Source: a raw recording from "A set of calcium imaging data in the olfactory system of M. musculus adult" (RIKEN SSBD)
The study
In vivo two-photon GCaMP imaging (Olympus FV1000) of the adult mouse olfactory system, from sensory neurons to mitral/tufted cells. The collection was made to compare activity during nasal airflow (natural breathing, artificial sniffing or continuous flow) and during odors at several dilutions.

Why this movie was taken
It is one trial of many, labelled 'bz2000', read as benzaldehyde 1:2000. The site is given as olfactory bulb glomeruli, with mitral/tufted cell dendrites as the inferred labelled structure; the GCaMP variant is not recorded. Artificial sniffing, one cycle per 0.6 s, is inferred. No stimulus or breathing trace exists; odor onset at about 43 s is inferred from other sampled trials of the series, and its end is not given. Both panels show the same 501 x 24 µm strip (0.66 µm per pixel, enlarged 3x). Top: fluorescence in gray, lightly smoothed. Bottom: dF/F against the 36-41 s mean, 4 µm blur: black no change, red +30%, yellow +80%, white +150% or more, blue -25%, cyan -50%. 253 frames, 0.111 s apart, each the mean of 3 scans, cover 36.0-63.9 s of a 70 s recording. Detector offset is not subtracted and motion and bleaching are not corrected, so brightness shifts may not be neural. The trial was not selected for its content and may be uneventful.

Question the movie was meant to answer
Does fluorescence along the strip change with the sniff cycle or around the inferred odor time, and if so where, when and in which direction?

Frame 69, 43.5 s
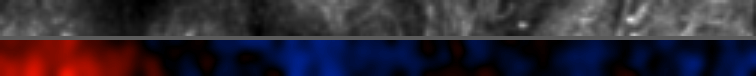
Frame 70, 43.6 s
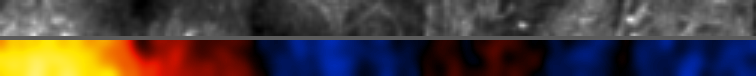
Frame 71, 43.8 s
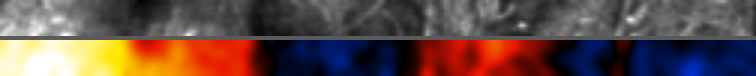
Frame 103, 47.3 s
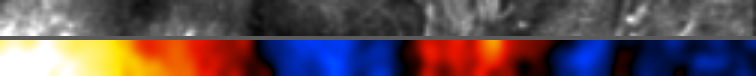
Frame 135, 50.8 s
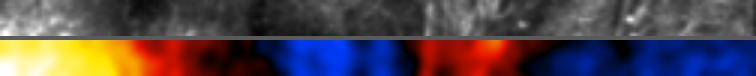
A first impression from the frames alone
The most strongly airflow-paced channel is the one odor turns down, in both baseline and sniff gain, before it overshoots. Seen: mid-strip had the largest sniff swing before odor. During odor it forms a sharply bounded low zone about one glomerulus wide between two strong responders, with about half its former swing. At 55.8 s it jumps above its old mean with full-size cycling. The neighboring territories that responded to odor had weaker airflow swings. Inference: loss of baseline and gain together fits benzaldehyde antagonizing or hyperpolarizing the sensory neurons that carry the airflow response, or presynaptic inhibition of their terminals. Either could produce a rebound at withdrawal. Purely subtractive postsynaptic inhibition would more simply lower the baseline and leave the swing, unless the signal is near a floor.

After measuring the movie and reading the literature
Odor quiets the strip's strongest sniff-driven patch, then rebounds
In one recording from a mouse olfactory bulb, the patch that pulsed most strongly with each puff of nasal air dimmed and lost about half of its pulsing during an odor, then sprang back above its starting level within about one sniff; the movie cannot show whether the nose or the brain circuit turned it down.

Limits first. This is one trial, one territory of seven measured, with no repeat, valve control or sensory-terminal recording. What was seen can be confirmed; why it happens cannot.

Before odor, the middle of the strip pulses with each artificial sniff at 1.67 Hz. Its core has the largest swing, and its swing is the largest fraction of the mean (14.5% against 5-10.5%), although averaged over whole territories R1, R2 and T4 pulse about as much in absolute units. When odor arrives, the first sniff response is cut short. Over six seconds its swing is 0.41 of baseline and its mean 0.78, recovering partly to 0.59 and 0.85. At 55.7-55.8 s it leaps above its old level, swing 1.25 and mean 1.28. All 27 of 27 blocks inside it show the loss.

Could processing have produced this? Averaging three scans lowers sniff amplitude by about 5%, equally at all times. Four brightness transforms give early swing ratios of 0.36-0.44. The dF/F panel gives about 0.52 and a smaller mean change (-14%), so the gray panel exaggerates percentages of mean. There is no projection in depth recorded; the excerpt starts at 36 s and so shows only seven seconds of baseline and eight of recovery. Lateral motion is at most 0.033 um at sniff frequency, and region R1 keeps its swing in the same frames. Neighbour light would mask the loss, not create it.

Evidence against the title: T4 is also turned down, R1 with similar pacing is not, and R2 dips early. Across seven regions the link between airflow strength and suppression is rho -0.71 (p 0.07) in absolute units but -0.11 in fractional units. It is one pairing, not a rule.

The first reader's mechanism cannot be judged. Loss of baseline and swing together would argue against subtractive inhibition only if the indicator were linear. With a supralinear response, as GCaMP has (established knowledge), subtraction fits as well as gain scaling. Mid rebounds while T1 stays bright, so T1 is not the suppressor; but it escapes exactly when T2 and T3 fall, as lateral inhibition predicts. An adaptation mirror image fits T2 and T3 but not T1.

The nearest opened paper, PMC8059884, reports that suppressed mitral/tufted responses usually come with less glutamate; PMC8578712 finds suppression survives GABA-B block, against the presynaptic option. What is left as new is the measured loss and rebound of airflow pacing in one territory, which the unopened source paper may already plot.

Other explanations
1. Lateral postsynaptic inhibition, or loss of external tufted-cell excitation, with the signal near a floor: about 45%. For: T2 and T3 are active alongside, offset coincides, nearby T4 is weakly suppressed and distant R1 is not; the subtractive model with a supralinear indicator fits. Against: suppression in print usually comes with less glutamate, though loss of external tufted drive would also lower glutamate.
2. Presynaptic GABA-B inhibition: about 5%, within 'other'. Against: suppressive mitral/tufted responses persisted under GABA-B block in PMC8578712.
3. Motion, focus, bleaching or scattered light: under 5%. Subtracting 5-20% of the neighbours' signal makes the loss larger (0.36 to 0.30), so added neighbour light does not create it. Axial drift is not measured, but a reversal in about 0.2 s at sharp borders is unlike it.
4. Airflow change with the odor valve: about 5% as the whole cause, and possible as a small part: R2 fell to 0.74 early and phases moved about 20 degrees later in mid, R1 and R2. No valve-only trial exists.
5. The pairing of airflow strength with odor suppression is coincidence: open, 1 territory, rho -0.71 or -0.11 depending on the measure.
6. Display, averaging or excerpting: see full report; rejected for the swing loss, not for exact percentages of mean.

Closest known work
Nearest: PMC8059884 (opened, passages): mitral/tufted suppression imaged with glutamate. Same: odor suppression of ongoing glomerular signal. It attributes it to reduced excitatory drive and lists sensory adaptation, receptor-level inhibition or loss of external tufted drive. Left as new, in the passages read: only the measured joint loss and rebound of the airflow-paced swing in one territory.
PMC8578712 (opened, passages): suppression persists under GABA-B block and vanishes under glutamate-receptor block; no airflow gain seen.
PMC6597857 (opened, passages): artificial inhalation; suppression visible only when prior activity is high; cites Economo et al. 2016 for more suppression at 2 Hz inhalation.
PMC11908152 (opened, passages): suppressed mitral/tufted glomeruli; more excitation goes with more suppression; lateral inhibition model.
PMC13116878 (opened, passages): glomerulus-specific, partly airflow-driven basal activity that permits graded decreases to odor.
PMC7335155 (opened, passages): antagonism of odor mixtures in sensory neurons.
PMC7378796 (opened, passages): sniff-locking without odor.
PMC3610170 and PMC12506969 (opened, passages): sniff-linked glomerular activity and airflow discrimination; neither passage set shows this.
PMC6474342 (Economo 2016) and PMC7443284 (Xu 2020): not in the open collection.

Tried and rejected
- Phase correlation failed on a software argument; replaced by cross-correlation with an injected-shift check.
- One linear gain on signal above a fixed floor: r 0.965 over windows, floor 25.6; fuller fits do not separate gain from subtraction.
- Onset latency to separate nose from circuit: T1's rise precedes mid's truncated transient and sampling is 0.11 s, so lateral inhibition has time.
- Mid-specific phase shift: its lag of about 20 degrees is shared by R1 and R2.
- Mirror-image adaptation across territories: not supported.
- A rule linking airflow strength to suppression: not shown.
- Scattered neighbour light as cause: correcting for it enlarges the effect.

